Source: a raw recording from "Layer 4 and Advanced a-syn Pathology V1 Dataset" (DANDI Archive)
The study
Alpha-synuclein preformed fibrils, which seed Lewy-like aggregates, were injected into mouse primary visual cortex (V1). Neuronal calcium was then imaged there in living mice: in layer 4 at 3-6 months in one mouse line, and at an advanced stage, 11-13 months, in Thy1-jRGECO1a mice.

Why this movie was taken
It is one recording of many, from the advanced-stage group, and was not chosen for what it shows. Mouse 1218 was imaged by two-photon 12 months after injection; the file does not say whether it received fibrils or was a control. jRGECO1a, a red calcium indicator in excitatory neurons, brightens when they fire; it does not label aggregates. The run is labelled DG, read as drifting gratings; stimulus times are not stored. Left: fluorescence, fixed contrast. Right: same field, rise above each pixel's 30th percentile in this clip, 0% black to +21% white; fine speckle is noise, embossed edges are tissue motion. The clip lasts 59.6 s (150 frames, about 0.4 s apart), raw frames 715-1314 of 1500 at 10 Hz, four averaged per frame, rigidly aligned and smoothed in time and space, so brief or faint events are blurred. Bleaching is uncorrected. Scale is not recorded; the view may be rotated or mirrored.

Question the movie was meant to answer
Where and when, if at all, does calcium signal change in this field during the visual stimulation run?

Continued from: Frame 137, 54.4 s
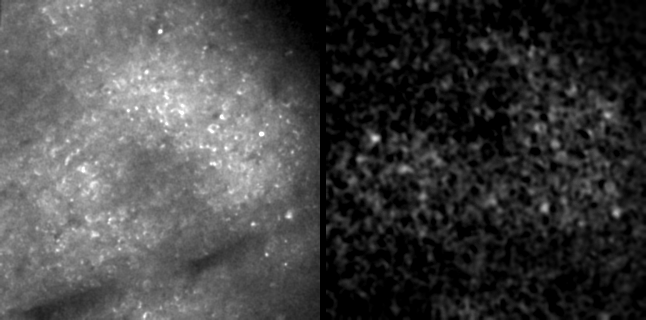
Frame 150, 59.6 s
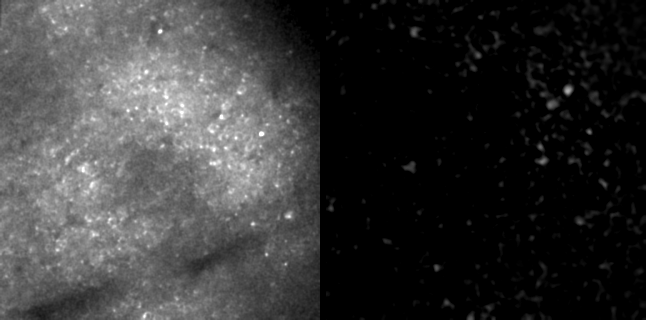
The cortex makes one more field-wide rise, then ends in one of its deepest troughs, while individual excitatory neurons keep firing in turn. A flank cell, faint at 55.2 s, exceeds the display range at 55.6-56.0 s as neuropil rises, and is nearly gone by 56.8 s, compatible with one strong burst. The compact lower-flank site is active for a third time at 57.2-58.0 s, and the upper cell of 17.2, 24.8 and 29.2 s returns at 57.2-57.6 s. The upper-margin soma of 50.4 s is active at 55.6-56.0 and again at 58.8-59.2 s. All three therefore fire repeatedly, at irregular intervals.

Neuropil stays moderately raised from 55.6 to 58.8 s. At 58.8 s another upper-flank cell saturates beside a neighbour that rises by 59.2 s. By 59.6 s the first has faded while the neighbour has become the stronger, despite near-total neuropil loss, so local firing is likely.

Waning shared input fits the trough; the dark spots at the flank punctum mark a slight sideways offset that cannot darken the whole field. Sparse, shifting activity that rides on shared fluctuations is the secure result; grating tuning and pathology remain untested.

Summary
Excitatory neurons in this V1 field fire sparsely and in turn, within neuropil whose calcium signal waxes and wanes. Firing admits calcium, jRGECO1a brightens, and pumps and indicator unbinding restore baseline, fast enough in Thy1-jRGECO1a mice (signal halved in about 0.1-0.2 s) [PMC6181368] that each 0.4-1.2 s event seen here may be one brief burst blurred by averaging. A two-lobed site above the dim central zone peaks at 6.0 s. Two distant somata fire together at 15.6-16.0 s, at least five cells at 18.8-19.6 s, upper cells relay at 24.8-26.0 s, and a soma opposite the bright flank peaks at 30.8-31.2 s. Groups light up near 42.0, 47.2 and 50.0 s; others peak at 23.2, 44.0-44.4, 53.6-54.0, 55.6-56.0 and 58.8 s. Several cells return: the upper-margin soma at 18.8-19.2, 32.4-35.2, 50.4, 56.0 and 58.8 s, another upper cell at 17.2, 24.8, 29.2 and 57.2 s, the two-lobed site, the marginal soma of 16.0 s and a lower-flank cell.

Neuropil rises repeatedly (5.6, 15.2, 29.2, 40.0, 42.0, 43.6, 47.2, 53.6 s) and sinks into troughs (22.4, 27.2, 34.0, 42.8, 46.0, 59.6 s), changing raw fluorescence by about 12% between extremes. Somata and puncta keep their position and contrast throughout, so shared input is a better explanation than movement. There is no net bleaching.

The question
Largely answered for where and when. Brief, soma-sized rises are scattered over the field, often above the dim zone, toward the upper margin, on the bright flank and near the opposite margin. The clearest are at 6.0, 15.6-16.0, 23.2, 30.8-31.2, 44.0-44.4, 50.0-50.8, 53.6-54.0 and 55.6-56.0 s; those at 15.6-16.0 and 50.0-50.4 s are plain in raw fluorescence. Sideways displacement is real but small; it explains the paired edges at bright puncta, not these events, including most of those near the frame edge. Calcium also changes across the whole field, without a regular rhythm. Without stimulus times, no event can be called grating-driven: a spontaneous run from another mouse in this dataset shows field-wide fluctuations of similar size. The movie says nothing about pathology.

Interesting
1. Somatic peaks cluster when neuropil is high: of about 80 strong local peaks, 47 fall in the quarter of frames with the highest neuropil and only 2 in the lowest. Common input probably recruits both, and the exceptions (34.8, 44.4, 59.6 s) show cells can also fire alone. I am fairly confident of the association, less so of its cause, since out-of-focus light from active cells adds to neuropil. Longer recordings with stimulus times would measure cell-to-population coupling.

2. Neuropil switches between raised and low states within a second, irregularly and not always evenly across the field. Fixed puncta barely follow it, which argues against blood absorption or laser drift; depth movement is unlikely but not excluded. In mouse V1, stimulus-independent neuropil modulations are known to be coherent across the cortical surface [PMC5519560]. My confidence in a mainly neural origin is moderate. Recording pupil, running and stimulus times would separate arousal from visual drive.

3. Very bright puncta persist throughout, mostly without activity-like changes. jRGECO1a puncta that overlap the lysosomal marker LAMP-1 are known from mouse V1 [PMC4846379], so this is the likeliest reading; an added share of lipofuscin at this age is a guess. Spectral imaging and unlabelled age-matched mice would test it; phospho-synuclein staining could ask whether any coincide with aggregates.

